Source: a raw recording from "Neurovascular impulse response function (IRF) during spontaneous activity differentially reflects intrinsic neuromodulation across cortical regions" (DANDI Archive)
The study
The authors use widefield imaging of dorsal cortex in awake, head-fixed mice to ask whether the coupling between spontaneous neuronal activity and haemodynamics depends on neuromodulation, while tracking pupil, whisking and body movement.

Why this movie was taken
It is one of many spontaneous-activity recordings; some mice were recorded before and after noradrenergic receptor blockade. This one is 50 to 60 min after injection (blockers not named), in a female Thy1-jRGECO1a mouse with a cannula and a window over one hemisphere, anterior up. Left: population neuronal calcium (jRGECO1a). Right: total haemoglobin (blood volume, from reflectance; dilating vessels brighten). Both show the same field as change from each pixel's clip median, so grey is not zero activity; black is outside the cortex. Genotype is listed as GRAB_NE, but no norepinephrine panel is shown. The 54 s excerpt (10 min recording) has 181 frames, 0.3 s apart; alternate haemoglobin frames are interpolated. No stimulus. Body movement rises at about 0-4, 8-10, 40-44 and 50-52 s. Single cells are not resolved; vessel artefacts can remain in calcium; motion and bleaching are uncorrected. Scale not recorded.

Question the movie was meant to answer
With noradrenergic receptors blocked, how do calcium and blood volume vary over the cortex, and how do they relate to each other and to behaviour?

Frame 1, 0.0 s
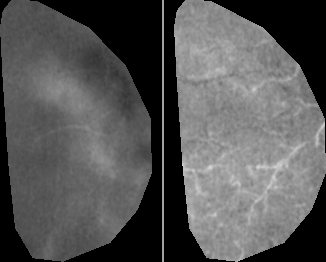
The dorsal cortex of one hemisphere is awake and unstimulated, so its pyramidal neurons fire in spontaneous patterns tied to arousal and movement. jRGECO1a, which Thy1 drives mainly in excitatory neurons, reports their pooled calcium. Active neurons, interneurons and astrocytes normally signal to arteriolar smooth muscle, which relaxes, so local blood volume rises about a second or two after firing. Locus coeruleus axons also release norepinephrine during arousal; it alters neuronal excitability and can constrict vessels directly through alpha-adrenergic receptors. With adrenergic receptors blocked, the recording tests how tightly blood volume still follows neurons and behaviour.

The clip opens during movement, with activity already uneven: calcium is higher along an oblique band from anteromedial, probably motor, cortex back toward lateral, probably somatosensory, cortex, and lower along the anterolateral margin. The fine arc crossing this band is probably a vessel artefact rather than neuronal activity. Haemoglobin does not copy the band. It stands out in branching surface vessels, especially a tree entering from the lateral side, probably middle cerebral artery branches that are wider than their clip median, while the tissue between is fairly even. That dilation may answer activity before the clip began, so one frame cannot establish coupling.

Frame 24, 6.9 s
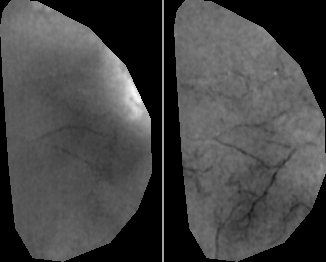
Blood volume is following local neuronal activity with a lag of roughly 1 to 2 s, so coupling clearly persists after blocker injection. During the movement bout, excitatory neurons across medial, central and posterior cortex raised their calcium together by 2.1 to 2.4 s and fell back by 3.6 s. As that rise began, at 1.8 s, vessels converging toward the midline and medial tissue briefly lost haemoglobin, perhaps veins squeezed by movement, though tissue shift could mimic this. Tortuous surface vessels over the same cortex, probably pial arterioles, then filled at 3.6 to 4.5 s and had relaxed to or below baseline by 6.9 s. Quiet regions behaved alike: low anterolateral, then lateral, calcium preceded falling haemoglobin there. The lateral tree, dilated at the start, is now narrowed, as its smooth muscle probably regains tone. The posterior calcium rise had little obvious vascular echo, so the match is imperfect.

From 5.1 s, calcium rose at a posterolateral focus, then strongly along the lateral and anterolateral margin, with a lull at 6.0 s and a peak at 6.3 s. No movement is listed and whisking stayed at its resting level, so internally generated activity is more likely than whisking. Lateral haemoglobin has begun to recover since about 6.3 s. The calcium arc overlies a haemoglobin vessel and has turned from bright to dark, supporting an artefact.

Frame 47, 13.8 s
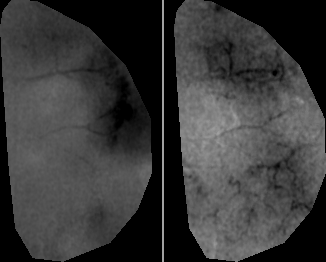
Blood volume now answers the lateral calcium rise left open earlier. Pial arterioles over that margin were clearly dilated by 8.1 s, and lateral haemoglobin peaked near 9.0 s. With the 8 to 10 s movement bout, excitatory neurons in medial, central and posterior cortex surged together at 9.3 to 9.9 s. At 9.6 s vessels converging toward the midline and medial tissue lost haemoglobin sharply and regained it within about a second, as at 1.8 s. Veins near the midline probably emptied briefly, since locomotion is known to lower haemoglobin early in large midline draining veins (PMC11931294), although tissue shift may contribute. Dilation then extended along the lateral tree, and medial and posterior arterioles were strongly filled by 11.4 s, about 2 s after the neuronal surge. Local signalling probably drives this, though dilation conducted along arterial walls could contribute.

The opposite sequence is equally clear: anterolateral calcium dropped by 10.2 s and haemoglobin there fell deeply through 11.4 to 12.6 s. A lateral burst peaking at 12.3 s preceded partial haemoglobin recovery by 13.8 s, while medial arterioles relaxed toward baseline. Those same lateral neurons are now unusually quiet. A compact lateral calcium patch at 11.4 s had no obvious dilation by 13.8 s. If the blockade is effective, such constriction need not require adrenergic receptors; withdrawal of neuronal dilator signals and returning myogenic tone could suffice.

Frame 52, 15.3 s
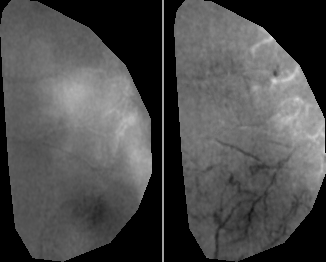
Excitatory neurons along the lateral cortex rebounded from their quiet state in an ordered sequence. Calcium rose first at the anterolateral margin at 14.1 s, reached farther back along the lateral margin by 14.4 to 14.7 s, and was concentrated laterally at 15.0 s while anterolateral neurons fell silent. By 15.3 s the lateral signal was fading and a broader, weaker rise occupied central cortex. This looks like a travelling wave, probably spread by intracortical or thalamocortical connections, although separate areas firing in turn could look similar at 0.3 s sampling. No body movement is listed here and whisking stayed at its resting level, so the sequence probably reflects quiet-rest or drowsy slow activity.

Lateral and anterolateral blood volume had already been recovering since about 12.9 s, following the 12.3 s lateral burst, and crossed its median near 14.4 to 15.0 s, when the arterioles became visibly bright. The 14.1 s rise can therefore account for only the latest part of this dilation. Medial blood volume settled further. Posterior vessels darkened to a low near 15.0 s despite a modest calcium rise between 14.4 and 15.0 s, so their fall probably reflects recovery from earlier dilation, with any new response still pending.

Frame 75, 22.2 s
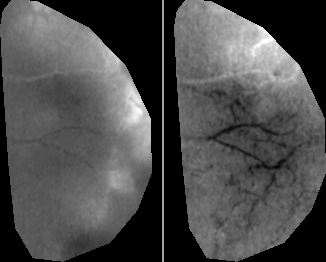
Lateral neurons and their blood supply completed a large cycle without listed body movement. Excitatory neurons along the lateral margin fired strongly at 16.5 to 17.1 s, strongest at 16.8 s, and were quiet by 17.7 s. The arteriolar tree filled from its lateral trunk inward, peaked around 17.7 to 18.6 s, then darkened deeply by 21.0 s as its dilator drive was withdrawn. Its posterior branches refilled too, from about 15.3 s to a peak near 18.0 s. Modest posterior calcium rises at 14.7 s and 16.8 to 17.1 s could contribute, as could dilation conducted along arterial walls.

Posterior coupling then failed: at 19.5 s posterior neurons fired more strongly than at any earlier time, yet posterior vessels kept narrowing through 22.2 s. Anterolateral and anterior neurons meanwhile surged at 18.9, 19.5 and 21.3 s with blood volume there staying high throughout, so coupling held locally. A brief burst may add little to a vascular cycle already under way.

Two vessels converging toward the midline lagged the tree: they were still dark at 16.5 s, bright at 18.6 to 19.8 s, and darkest now, while the arterioles are already recovering. These are probably veins draining the same tissue, so their signal reflects blood passing downstream. Lateral neurons are active again, with their vascular response pending.

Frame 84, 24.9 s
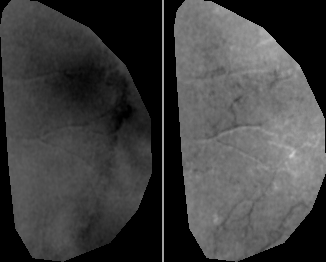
Excitatory neurons are cycling quickly between widespread quiet and local bursts, while blood volume follows more slowly. Anterior neurons fired at 22.5 s, then lateral calcium collapsed by 22.8 s, with a strip back to posterolateral cortex deeply quiet. Anterior neurons fired again within the next 0.3 s, followed at 23.4 s by the anterolateral margin and a strengthening posterior patch. A compact posterolateral burst came at 24.0 s and a weaker lateral one at 24.6 s, before anterolateral and lateral neurons fell silent. Separate foci rising together fit one simple travelling wave poorly. Neither movement nor raised whisking is recorded and the pupil is near its usual size, so quiet-rest or drowsy up/down-like states are the likelier source.

The pending lateral response arrived modestly: haemoglobin had been climbing since about 21.9 s and peaked at 24.0 to 24.3 s, about 2 s after the 22.2 s activity. Anterolateral blood volume declined from its high, with no obvious dilation yet from the 23.1 s burst.

The converging vessels lost their darkening as the lateral vessels filled, without a clear lag, and now show paired light and dark edges. Tissue motion may contribute, so my venous interpretation is less secure.

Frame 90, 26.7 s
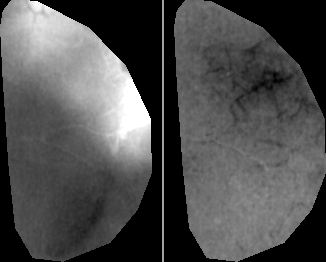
Excitatory neurons have just fired in the strongest burst of this interval, before their vessels could respond. Smaller bursts came first: anterior and anterolateral at 25.2 s, lateral at 25.5 to 25.8 s, then a lull. A compact lateral focus reignited at 26.4 s, and within 0.3 s calcium surged along the lateral margin and anterior cortex while posterior cortex stayed quiet. Near-simultaneous recruitment at both sites suggests shared thalamic or arousal drive. No body movement is listed and whisking is at its resting level, so the burst probably arises internally.

Anterolateral arterioles meanwhile narrowed progressively and are now deeply dark beneath active neurons. The brief 23.1 s burst still shows no dilation after 3.6 s, so the surrounding quiet probably outweighed it. Posterior vessels recovered by about 26 s, plausibly answering the 23.4 to 24.0 s activity.

The converging vessels stayed bright after lateral blood volume waned, which fits veins, but abrupt edge changes at 26.4 to 26.7 s suggest tissue motion.

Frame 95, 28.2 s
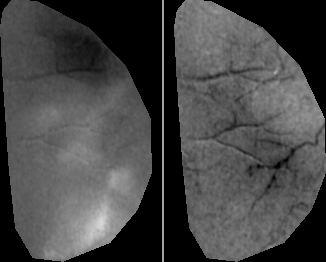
The anterior vessels have now answered the 26.7 s burst. Anterolateral arterioles began to refill by 27.6 s and are close to baseline at 28.2 s, with the tissue toward the lateral margin now brighter than its median. That is a lag of about 1 to 1.5 s, and it comes while the anterolateral neurons above have already fallen silent, so blood volume reflects earlier firing.

The lateral tree did the opposite, narrowing from 27.3 s along its trunk and posterolateral branches. Its trunk crosses cortex that was still firing at 27.3 s, but its branches serve cortex that was quiet until about 27.0 s, so downstream demand may set tone in the feeding artery.

Central and anterolateral calcium collapsed at 27.6 s while the lateral margin only weakened; all rebounded at 27.9 s and fell again, an alternation fast enough that sampling may miss the true rhythm. Posterior neurons became active at 27.6 s and still fire posterolaterally, with dilation pending.

The converging vessels are dark again, perhaps as veins drain, though their light edges at 27.0 s keep motion possible.

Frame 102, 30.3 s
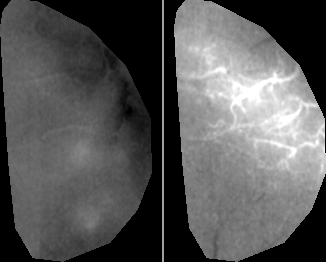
Blood volume is now surging across anterolateral, central and lateral cortex while most neurons beneath are quiet, because arterioles are still responding to earlier firing. Excitatory neurons fired in an oblique band from anteromedial to lateral cortex at 28.5 s and again, more strongly, at 29.1 s, when most of the exposed cortex joined in the broadest burst so far. Arterioles beneath its brightest central part stood out by 29.4 s and were strongly dilated by 30.3 s, a lag of about 1 to 2 s. Central haemoglobin had been climbing since about 27.6 s, so dilation from the 26.7 s burst probably added to it.

The lateral tree reversed its constriction from the lateral trunk inward. Its anterior branch is now bright, but its posterior branches have only regained baseline. Posterior neurons fired strongly at 28.2 to 29.4 s without clear dilation yet, so either the response is slow or coupling is weaker there.

The converging vessels filled after the arterioles, as veins would, but their paired edges vanished abruptly between 30.0 and 30.3 s, pointing to tissue motion. The broad arteriolar dilation persists through that change.

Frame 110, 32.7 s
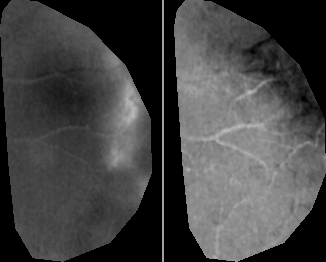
The arterioles have now given back the surge, because the neurons that drove it stayed quiet. Lateral and anterolateral calcium fell further from 30.6 s, and the silence spread back along a lateral strip by 31.5 s. Dilation held at 30.6 s, faded from 31.2 s, and blood volume along the anterolateral and lateral margin is now well below its median. Withdrawal of dilator signals and returning myogenic tone could explain this.

Posterior blood volume, left open earlier, did rise: the lateral tree's posterior branch filled strongly by 31.2 s, with finer posterior vessels following, about 2 to 3 s after the 28.2 to 29.4 s firing. That could be a slower response, but the strong 19.5 s posterior burst had none, and medial and posterior vessels have been swelling and narrowing about every 7 s. Some of this filling may therefore belong to a slow vascular rhythm or to dilation conducted from the trunk.

The converging vessels, and another reaching the posterior edge, stand out at 32.4 to 32.7 s after the arterioles waned, strengthening the venous reading, although dark edges at 32.4 s keep motion possible.

Lateral neurons have just fired in a strong burst between 32.4 and 32.7 s while central cortex stays quiet; its vascular response is pending.

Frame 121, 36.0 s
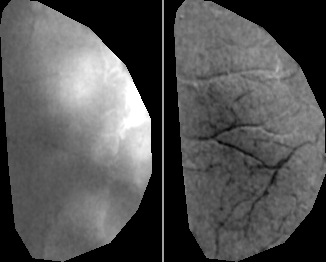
Excitatory neurons have just recruited into their broadest surge since the 29.1 s burst, after a widespread lull had let the arterioles constrict. The 32.7 s lateral burst faded by 33.3 s, and lateral cortex was deeply quiet at 33.9 to 34.2 s. Anterior and posterolateral foci rose at 34.8 s, then the anterolateral margin at 35.4 s. By 36.0 s anterior, lateral and posterior neurons were all active, suggesting shared arousal or thalamic drive; neither movement nor raised whisking is recorded. Sharp branching edges in the lateral calcium suggest vessel artefact, so its amplitude there is uncertain.

Constriction spread from the anterolateral margin to anterior, central and posterior arterioles by 34.2 s. Central vessels darkened about 2 s after neurons above them fell quiet. The margin refilled from 33.6 to 34.8 s, plausibly answering the lateral burst, but the lateral tree stayed narrow.

The converging vessels darkened only after the arterioles, again fitting veins, though paired edges on some vessels at 36.0 s suggest motion. The surge's vascular response is pending.

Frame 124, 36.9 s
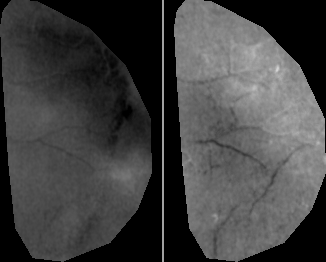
The anterior arterioles are filling further just as the neurons beneath the latest surge fall silent. Anterior excitatory activity shifted farther forward at 36.3 s while the lateral margin kept firing. By 36.6 s both had faded and a compact burst appeared farther back along the lateral margin. By 36.9 s anterior and lateral calcium had dropped deeply below its median, leaving only a weakening remnant of that posterolateral burst. The fall may reflect synchronised withdrawal of excitation, as in a drowsy down-like state. Its darkest, sharp-edged part lies where the surge looked brightest, so vessel artefact may exaggerate both extremes.

Haemoglobin over anterior and central cortex had been recovering since constriction eased at about 34 to 34.5 s, before the surge, and kept rising through 36.9 s, strongest in patches beneath the anterior activity of 36.0 to 36.3 s. The build-up at 34.8 to 35.4 s could have added to it with the usual lag of 1 to 2 s, but release from constriction came first. The lateral tree is only partly recovered. The more posterior converging vessel is still dark, consistent with delayed venous filling. A vascular response to the posterolateral burst is pending.

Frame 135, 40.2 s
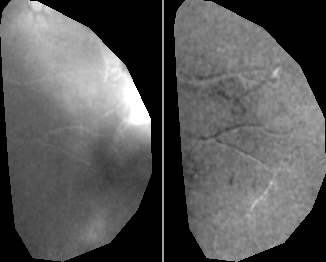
Excitatory neurons along the anterolateral and lateral margin are now firing in one of the strongest surges so far, while the arterioles beneath have yet to answer. Smaller foci came first: anterior by 37.2 s, lateral by 37.8 s, and posterior by 38.1 s. Anterolateral cortex fell deeply quiet at 39.0 s, surged at 39.3 to 39.6 s, lapsed at 39.9 s and surged again at 40.2 s, with activity also concentrated along the lateral margin. Body movement is listed from about 40 s, but medial cortex is still quiet, and similar lateral surges came in stretches without movement or whisking. The surge therefore probably belongs to the same internally generated activity, although arousal before movement remains possible.

The pending posterolateral response has arrived: the lateral tree's posterior branch, constricted at 36.9 s, was bright by 39.0 s, about 2 s after that burst. Anterior arterioles stayed filled until about 38.4 s, then relaxed, and central vessels are now dark. The 37.8 to 38.4 s lateral bursts have been followed by a dip and only a slight rise, so coupling remains imperfect.

The converging vessels changed from dark to bright and back, but paired edges at 38.1 to 38.4 s suggest motion, leaving venous filling uncertain.

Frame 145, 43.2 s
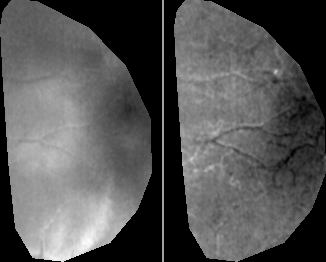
Movement has shifted cortical activity away from the lateral margin, and blood volume is redistributing with it. Lateral excitatory neurons fell quiet by 40.8 s, and deeply so by 41.1 s, as calcium shifted to anterolateral, then anterior-central cortex. A broad medial and posterior rise followed by 41.7 s, with a focused central-medial burst at 42.3 to 42.6 s and the strongest firing now posterior. Medial and central recruitment of this size also marked the two earlier movement bouts and no other moment so far, so it is probably tied to behaviour.

The 40.2 s lateral surge yielded only a modest anterolateral and lateral blood-volume rise at 40.8 to 41.1 s. The lateral tree then narrowed from 41.1 to 41.7 s, and lateral tissue is now deeply depleted under persistent neuronal quiet. Tortuous medial arterioles have meanwhile dilated, about 1 s after the central burst, as they did after the first movement bout. Posterior cortex has not clearly dilated despite activity since 41.7 s.

At 42.0 s the converging vessels and medial tissue lost haemoglobin sharply and recovered within about 0.6 s, as in both earlier bouts. Veins near the midline probably empty briefly as movement begins, as reported in running mice (PMC11931294), although vessel displacement here is also clear and could supply part of the darkening.

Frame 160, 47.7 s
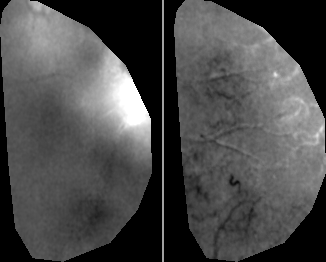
Cortical drive has swung back from medial to lateral cortex as the movement bout ended, with blood volume following. Medial arterioles kept dilating to a peak near 44.7 s, about 2 s after the central-medial burst, although the neurons above were already fading. The pending posterior response arrived by 44.7 s, when fine vessels and a posterolateral branch filled some 1.5 to 3 s after posterior firing. Both regions then lost blood volume and are now below their medians, probably as dilator drive ended.

Anterolateral vessels were most constricted at 44.7 to 45.6 s despite a modest calcium rise there at 44.7 s, so preceding quiet probably dominated. Lateral neurons emerged from silence by 45.9 s, burst at 46.2 to 46.5 s, were quiet at 46.8 s, fired again at 47.1 s, and now surge along the lateral and anterolateral margin without listed movement, too bright on this scale to rank against earlier surges. Lateral blood volume was already rising by 46.2 s, so refilling began as silence ended, and the filled lateral trunk and anterolateral loops probably add the response to the 46.2 s burst. The response to the present surge is pending.

The converging vessels brightened after the medial arterioles, as veins would, though paired edges keep motion possible.

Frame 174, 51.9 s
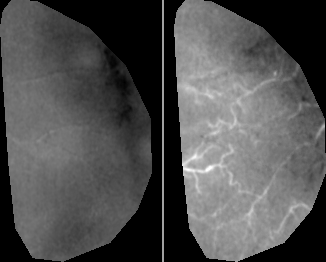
Movement has again swung drive from lateral to medial cortex, and blood volume has followed. The pending 47.7 s surge, one of several lateral bursts between 46.2 and 48.6 s, was answered: lateral arterioles brightened by 48.3 s, peaked around 49.2 to 49.8 s as calcium faded, and dilation reached anterior and central branches, perhaps partly by conduction along their walls.

Around movement onset, excitatory neurons in central-medial cortex began firing at 50.1 s and were strongly active by 50.4 s, broadening forward by 51.3 s. Branching arterioles entering from the midline, probably anterior cerebral artery branches, filled by 51.3 s and are strongly dilated now, about 1 to 1.5 s after firing began. Lateral neurons have fallen deeply quiet, and anterolateral tissue is losing blood volume. Posterior branches filled more slowly after the 48.3 to 49.2 s posterior activity; the 51.3 s posterior burst is too recent to judge.

At 50.4 s the converging vessels and a more anterior one darkened abruptly while lateral arterioles stayed bright, then recovered by 51.0 s. This has now accompanied medial recruitment in all four movement bouts. Raised intracranial pressure, known to accompany locomotion (PMC8802326), could briefly compress veins, but tissue displacement is also marked here.

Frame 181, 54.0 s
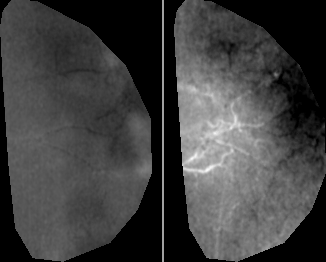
Lateral and anterior cortex are giving up blood volume after sustained neuronal quiet, while medial and central cortex stay filled by the movement-related activity. Excitatory neurons made a weaker, broad central burst at 52.2 s, and its anterior part collapsed by 52.5 s as lateral silence deepened and lasted to 53.4 s. Haemoglobin along that margin then fell to one of its deepest lows, spreading to anterior cortex by 54.0 s. Midline-entering arterioles are past their peak, but central-medial tissue stays bright, probably mainly from the strong firing of 50.4 to 51.6 s with some addition from the 52.2 s burst. Posterior branches stayed filled until about 52.8 s and faded by 53.4 s, so any response to the 51.3 s burst was small.

Vessels converging toward the midline and posterior edge brightened from 53.4 s, as veins might, although strong paired edges indicate motion. Compact anterolateral and lateral foci fired at 53.7 s, and activity reached the lateral margin by 54.0 s, its vascular answer unseen. Across the clip, local coupling persists without being uniform; lacking a pre-blocker comparison, it cannot show what norepinephrine contributes.

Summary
Excitatory neurons in this awake cortex fire in local and widespread bursts. Pial arterioles probably receive dilator signals from that activity, so blood volume follows, by about 1.2 to 1.5 s anteriorly and about 2 s over lateral, central and medial cortex. When neurons fall quiet, the vessels constrict again, probably through returning myogenic tone. In each of the four movement bouts, medial calcium rose to 8 to 10% (near 2, 9.6, 42 and 51 s), a size not reached between bouts, and medial arterioles then dilated. Between bouts, with no listed movement and whisking at rest, activity repeatedly rose and collapsed along the anterolateral and lateral margin. Lateral firing at 16.8 s preceded filling of the lateral tree at 17.7 to 18.6 s and deep constriction by 21.0 s. The clip's broadest burst, at 29.1 s, preceded the large dilation at 30.3 to 30.6 s. By 54.0 s medial and central blood volume remained high while the quiet lateral margin was depleted. Vessels converging toward the midline often changed later and are probably veins, though tissue motion obscures them.

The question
The movie answers this partly. After blocker injection, calcium varies quickly and regionally, while blood volume follows more slowly. Local coupling persists: over lateral, central and medial cortex, calcium smoothed over about 2 s tracks blood volume well (correlations about 0.7 to 0.85). It is uneven: in posterior cortex the match was no better than with time-shifted calcium, and a strong posterior burst at 19.5 s was followed by no dilation. Movement accompanied medial and central recruitment, whereas strong lateral surges (26.7, 47.7 s) came without movement or raised whisking. A recording of the same mouse 10 minutes later showed similar lags. A pre-injection recording does not settle what norepinephrine contributes: coupling was not clear there and blood-volume swings were smaller, but the mouse moved almost continuously. Blockade is also unconfirmed, with no norepinephrine signal.

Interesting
Lateral neurons fell silent as medial and central neurons became active around 41 to 43 s and 50 to 53 s. This could reflect a change in behavioural drive or competition between networks. I am moderately sure of the pattern but not its cause. Aligning many bouts to whisking and pupil, then silencing medial cortex, would test it.

Midline-converging vessels and medial tissue lost haemoglobin for about a second at 1.8, 9.6, 42.0 and 50.4 s, once per movement bout, just as medial neurons began firing. Large draining veins show an early haemoglobin fall in running mice (PMC11931294), perhaps making room for arteriolar filling. Confidence is moderate for the timing and low for vein emptying, since displacement is clear at 42.0 and 50.4 s. Motion-corrected vein diameters with intracranial pressure would test it.

Medial and posterior blood volume swelled about every 7 s, even at 18 s when medial calcium was low. This could be vasomotion, conducted dilation, or drive from cells jRGECO1a misses, and it may explain some apparent posterior responses. Confidence is low from eight cycles; the later recording was slower, near 11 s. Longer records with focal silencing would test it.

The intense 40.2 s lateral surge gave only a modest blood-volume rise, whereas the burst train around 47.7 s was followed by strong, spreading dilation from a constricted start. Starting tone, burst pattern or ensuing movement could set the response. Confidence is low, from two events and clipped calcium. Matched optogenetic bursts at rest and during movement, before and after blockade, would separate these.

